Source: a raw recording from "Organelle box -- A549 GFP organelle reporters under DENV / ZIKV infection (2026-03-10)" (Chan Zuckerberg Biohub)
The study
Live A549 human lung adenocarcinoma cells, each well carrying one GFP-tagged organelle marker, were imaged in 3D every 6 hours on a spinning-disk confocal, in two uninfected wells, a dengue-infected well and a Zika-infected well.

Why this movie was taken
It is one of 16 fields from dengue well C3 with this marker, part of a systematic collection; nobody chose it for what it shows, and it may be uneventful. Left panel: GFP-tagged ACTB, a marker for the actin cytoskeleton, as a maximum projection that may not span the cells' whole depth; gamma 0.7, and the brightest parts can saturate. Right panel: label-free phase of the same field, one plane. Only 4 frames, at 0, 6, 12 and 18 h after the first frame; filming began a few hours after virus was added, at an unstated dose. 0.353 µm per pixel. No channel reports which cells are infected. Cells can move, divide or detach unseen between frames. No correction for bleaching, drift or focus was added. Fields of one well may overlap and are not independent replicates.

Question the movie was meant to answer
Do cell shape, cell number or the distribution of GFP-tagged actin change over 18 h in the dengue-infected well, and how does this compare with the Zika and uninfected wells?

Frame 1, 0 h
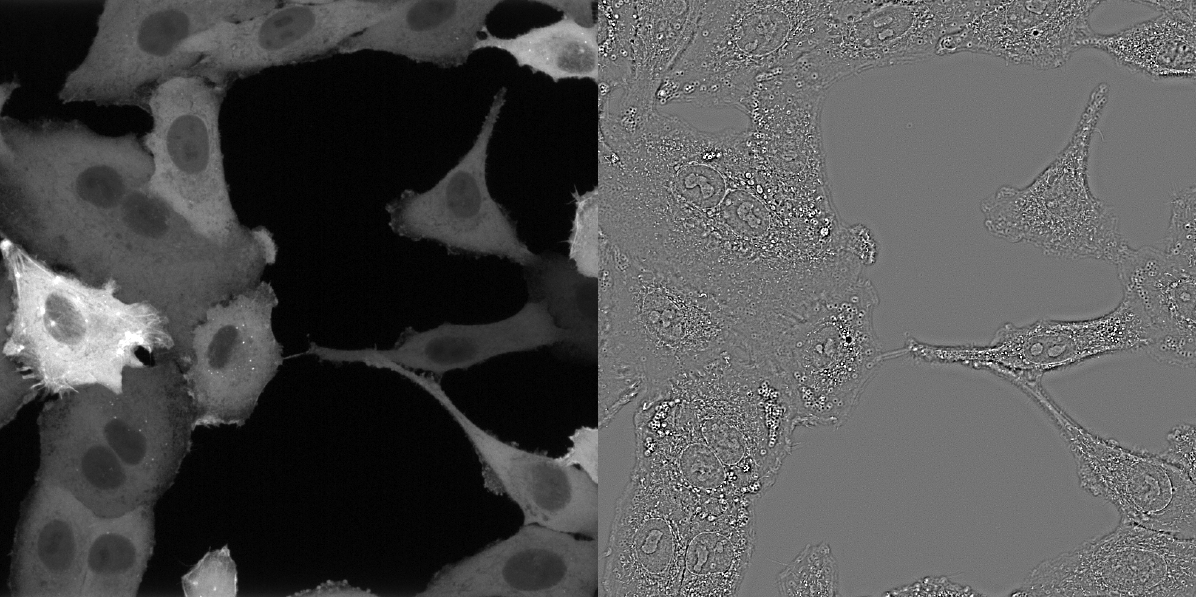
These A549 cells, a lung epithelial tumour line, crawl and hold their shape by cycling actin between soluble monomers and filaments. Branched filaments push out lamellipodia, bundles form spikes, and myosin-bearing stress fibres pull on adhesions. GFP-ACTB labels both pools, so an even glow is probably largely unpolymerised or unresolved actin, while sharp lines and bright rims report filaments. Dengue virus enters by endocytosis and replicates on remodelled ER membranes in the cytoplasm; the experiment asks whether this eventually alters actin, cell shape or cell number.

Now, a few hours after virus was added, the cells look healthy: they are flat and well attached, forming loose islands around open substrate that still makes up nearly half of the area. Most show diffuse GFP-ACTB with darker nuclei, as expected if actin is mostly kept cytoplasmic. One much brighter cell, with similar ones cut off by the borders, has stress fibres, peripheral spikes and dense patches, probably reflecting higher reporter expression at least as much as different actin organisation. A smaller neighbour carries scattered puncta, possibly endocytic or vesicle-associated actin. Elongated cells extend thin processes across the gap, one reaching that neighbour. The largest cell appears binucleate, which is not unusual in tumour lines, whereas another close pair of nuclei has a cell boundary between them and so belongs to two adjoining cells. Nothing here identifies infected cells, so this serves as the early reference state, not a true pre-infection baseline.

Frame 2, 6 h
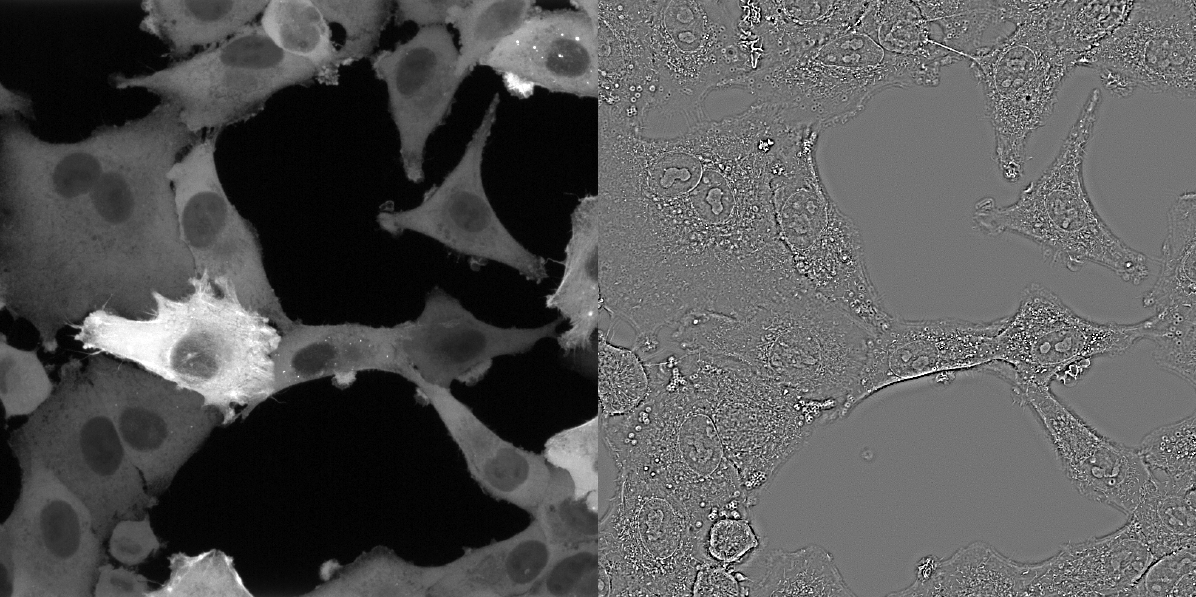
The cells are migrating, rearranging their contacts and dividing, with no field-wide actin collapse or cell loss. The bright GFP-ACTB cell has moved roughly 40 µm between its neighbours, about 7 µm per hour on average, and its nucleus slightly farther. It now has a broad, spiky edge on its forward side and a narrower opposite end with fine fibres, which fits actin-driven protrusion at the front and myosin-driven retraction behind, although the path between frames is unseen.

A division has just been completed beside the lower-left island. Two small, rounded cells sit side by side, each with a narrow, bar-like nucleus lying parallel to the other, as expected of sisters leaving telophase before they respread. Of the two adjoining cells there at the start, only one remains flat, so the other is probably the mother. A cell at the left border has also rounded up, perhaps to divide.

The punctate neighbour has moved into the gap and stretched into a bridge with the elongated cells. The smooth, concave margin under the bridge suggests tension, probably borne by cortical actomyosin. Its puncta persist, so they may be a lasting feature of that cell. Another cell now reaches into the gap from above, and the largest cell keeps both nuclei. None of this requires infection; movement and division are ordinary for A549 cells.

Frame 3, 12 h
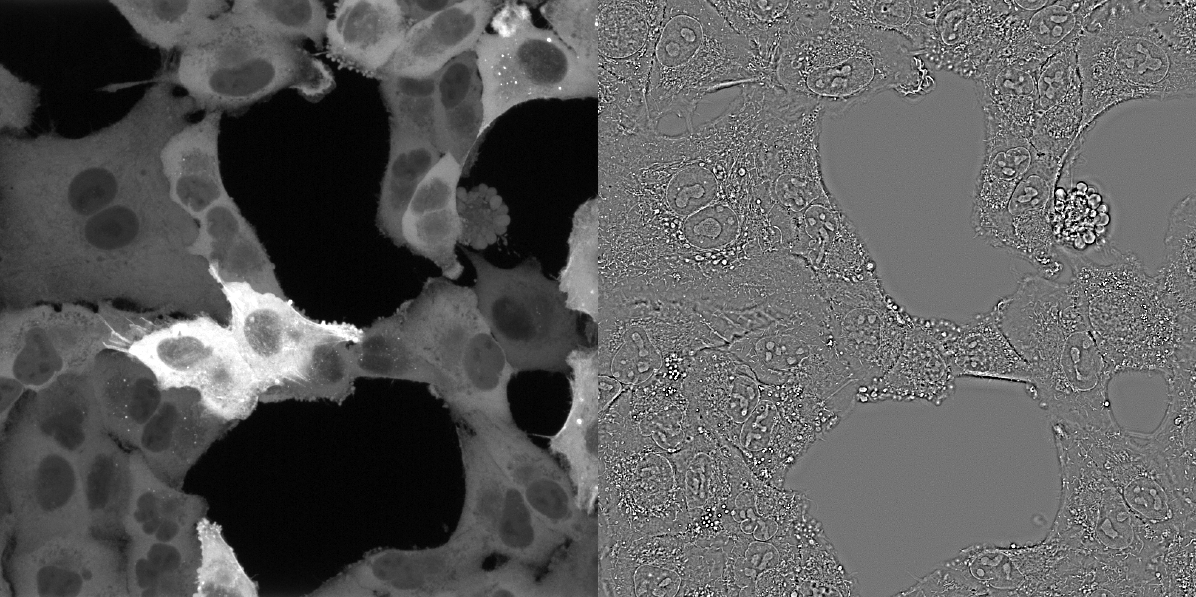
The population is growing while one cell appears to be dying. Visible nuclei have risen from about 25 to about 35 and the cells now cover about 70% of the area, up from 59%, through division, immigration and spreading. Where there was one very bright GFP-ACTB cell there are now two adjoining, equally bright ones, most simply daughters that inherited its high expression, although mitosis fell between frames. The punctate bridge cell has probably divided too: two nuclei now lie side by side, with puncta around both, supporting the idea that the puncta are a lasting feature of this lineage.

The rounded sisters by the lower-left island have probably respread, because two flat cells now lie there. Both have deeply multilobed nuclei, and a nearby cell has a small satellite body like a micronucleus. Envelope reassembly around poorly gathered chromosomes would produce such shapes; in HeLa cells micronuclei form after mitosis from lagging chromatids or chromatin bridges (PMC2851613).

One of the bright pair extends a tapered, fibre-rich process along the bridge, so protrusion and adhesion continue. The isolated triangular cell is gone, and within about 5 µm of where its nucleus lay a rounded cell of similar GFP-ACTB level is covered in large blebs. This is probably that cell in apoptosis, in which actomyosin contraction drives the membrane off its cortex, though the link is unseen. One death does not implicate dengue, and actin elsewhere looks intact.

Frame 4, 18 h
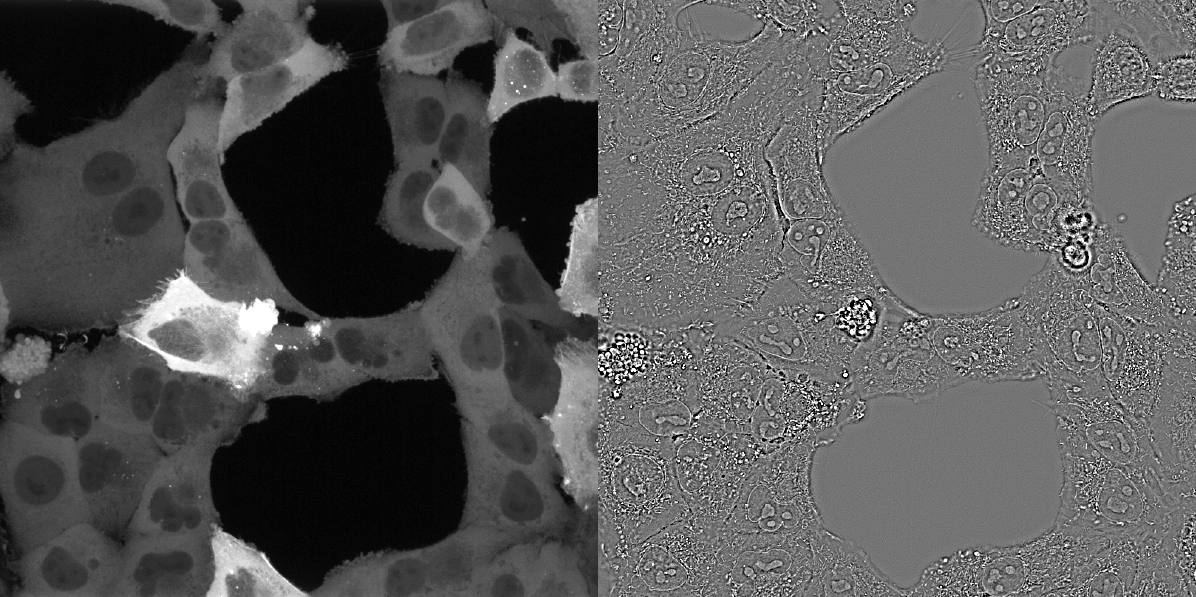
Cell death is now more prominent, and growth has stalled: about 35 nuclei are visible, as six hours earlier, and the cells still cover about 70% of the area. Of the two very bright GFP-ACTB cells, one remains spread, with its nucleus, fine fibres and edge spikes intact. The other has probably died by apoptosis: a compact, blebbed body with the same intense label sits against the survivor, and bright fragments lie along the bridge where its process ran. Their saturated signal probably reflects actin packed into a shrunken, thick body, rather than new polymerisation.

A second blebbed body lies at the left edge in place of a flat, vacuolated cell. The earlier blebbing cell is gone, and two small round bodies seen in phase nearby are probably its remnants; they overlie a brighter neighbour, so their own label is hard to judge.

Division nevertheless continues. At upper right, where one bright punctate cell lay flat, two compact cells with puncta are joined by a narrow neck, which fits daughters late in cytokinesis. The bridge cells persist with lobed nuclei, and their neighbours keep smooth, concave margins and largely diffuse actin.

Dengue can kill cells, but A549 cultures that were entirely infected showed no obvious change in morphology at 28 h (PMC3966871). High reporter expression, light stress or ordinary turnover could also explain these few deaths.

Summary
A549 cells use branched actin to protrude, actomyosin to pull on adhesions and neighbours, and a contractile ring to divide. At 0 h they form flat islands around open substrate, with mostly diffuse GFP-ACTB and a few filament-rich cells. By 6 h the brightest cell has moved about 40 µm between its neighbours, the punctate cell has joined elongated cells in a bridge with a smooth, probably tensile margin, and a pair of rounded sisters has just left mitosis. By 12 h many more nuclei are visible and the islands have joined around smaller gaps, which fits proliferation with some immigration. The bright cell appears to have produced two daughters, the rounded sisters seem to have respread with multilobed nuclei, and another cell blebs extensively. By 18 h one of the bright pair has apparently died beside its surviving partner. A second blebbed body lies at the left edge, and the earlier one is probably reduced to remnants, while a punctate cell at upper right seems to be finishing division. Most cells remain spread and connected, but the net gain in nuclei and covered area has stopped.

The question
The movie answers this partly. Visible nuclei number about 18, 25, 35 and 35 at the four times, and covered area rises from 53% to 59% and 70%, then stays level; lobed nuclei and movement across the borders make the counts approximate. Cells change from separate, elongated forms to a more connected network between 0 and 12 h, as growth and migration would predict. GFP-ACTB stays mainly diffuse in most cells, with filaments and spikes in the brightest ones; the clear redistribution is in the dying cells at 12 and 18 h. There is no field-wide actin collapse.

Other fields show the same growth: cover rises from 44–48% to 61–73% in three uninfected fields, from 57% to 75% in another dengue field and from 34% to 44% in one Zika field. Actin stays largely diffuse in all of them. Compact, rounded or blebbed bodies that look dying at 18 h number two to three here, two in the other dengue field and about three in the Zika field; the uninfected fields show none newly formed, only one heavily blebbed cell that persists from 0 to 18 h. This hints at more death in the infected wells, but the numbers are tiny, the fields few and infected cells unidentified. A549 cells fully infected with dengue looked like mock cells at 28 h elsewhere (PMC3966871), so a dengue effect remains unproven.

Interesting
Lobed nuclei: nuclei are mostly smooth ovals at 0 h, but several are notched or multilobed at 12 and 18 h, while the large binucleate cell keeps smooth nuclei. Two of the most lobed lie where the telophase sisters sat at 6 h, which favours faulty or recently completed mitosis. Uninfected fields also contain notched and multilobed nuclei, so infection is not required. I am fairly sure of the shapes and moderately sure of the mitotic link. Score blinded nuclei across wells, and image DNA and lamin every few minutes.

Unequal fates: one of the bright pair dies while the other survives at 18 h. GFP-actin fusions are reported to disturb spreading, migration and adhesion (PMC3151273), so high expression may burden cells, or the death may be chance. Confidence is low with one pair, whose division was unseen. Relate expression to survival across fields, with a caspase reporter.

Persistent puncta: the bridge cell's puncta last from 0 to 12 h, around both apparent daughter nuclei, and bright fragments from the dying neighbour confuse them at 18 h. Another punctate cell at upper right keeps its puncta through all four frames and into both apparent daughters. Puncta also occur in uninfected cells, so they need not reflect virus. They could be endosomal actin or reporter aggregates. Persistence is moderately certain, identity unknown. Test with phalloidin and endosome markers.

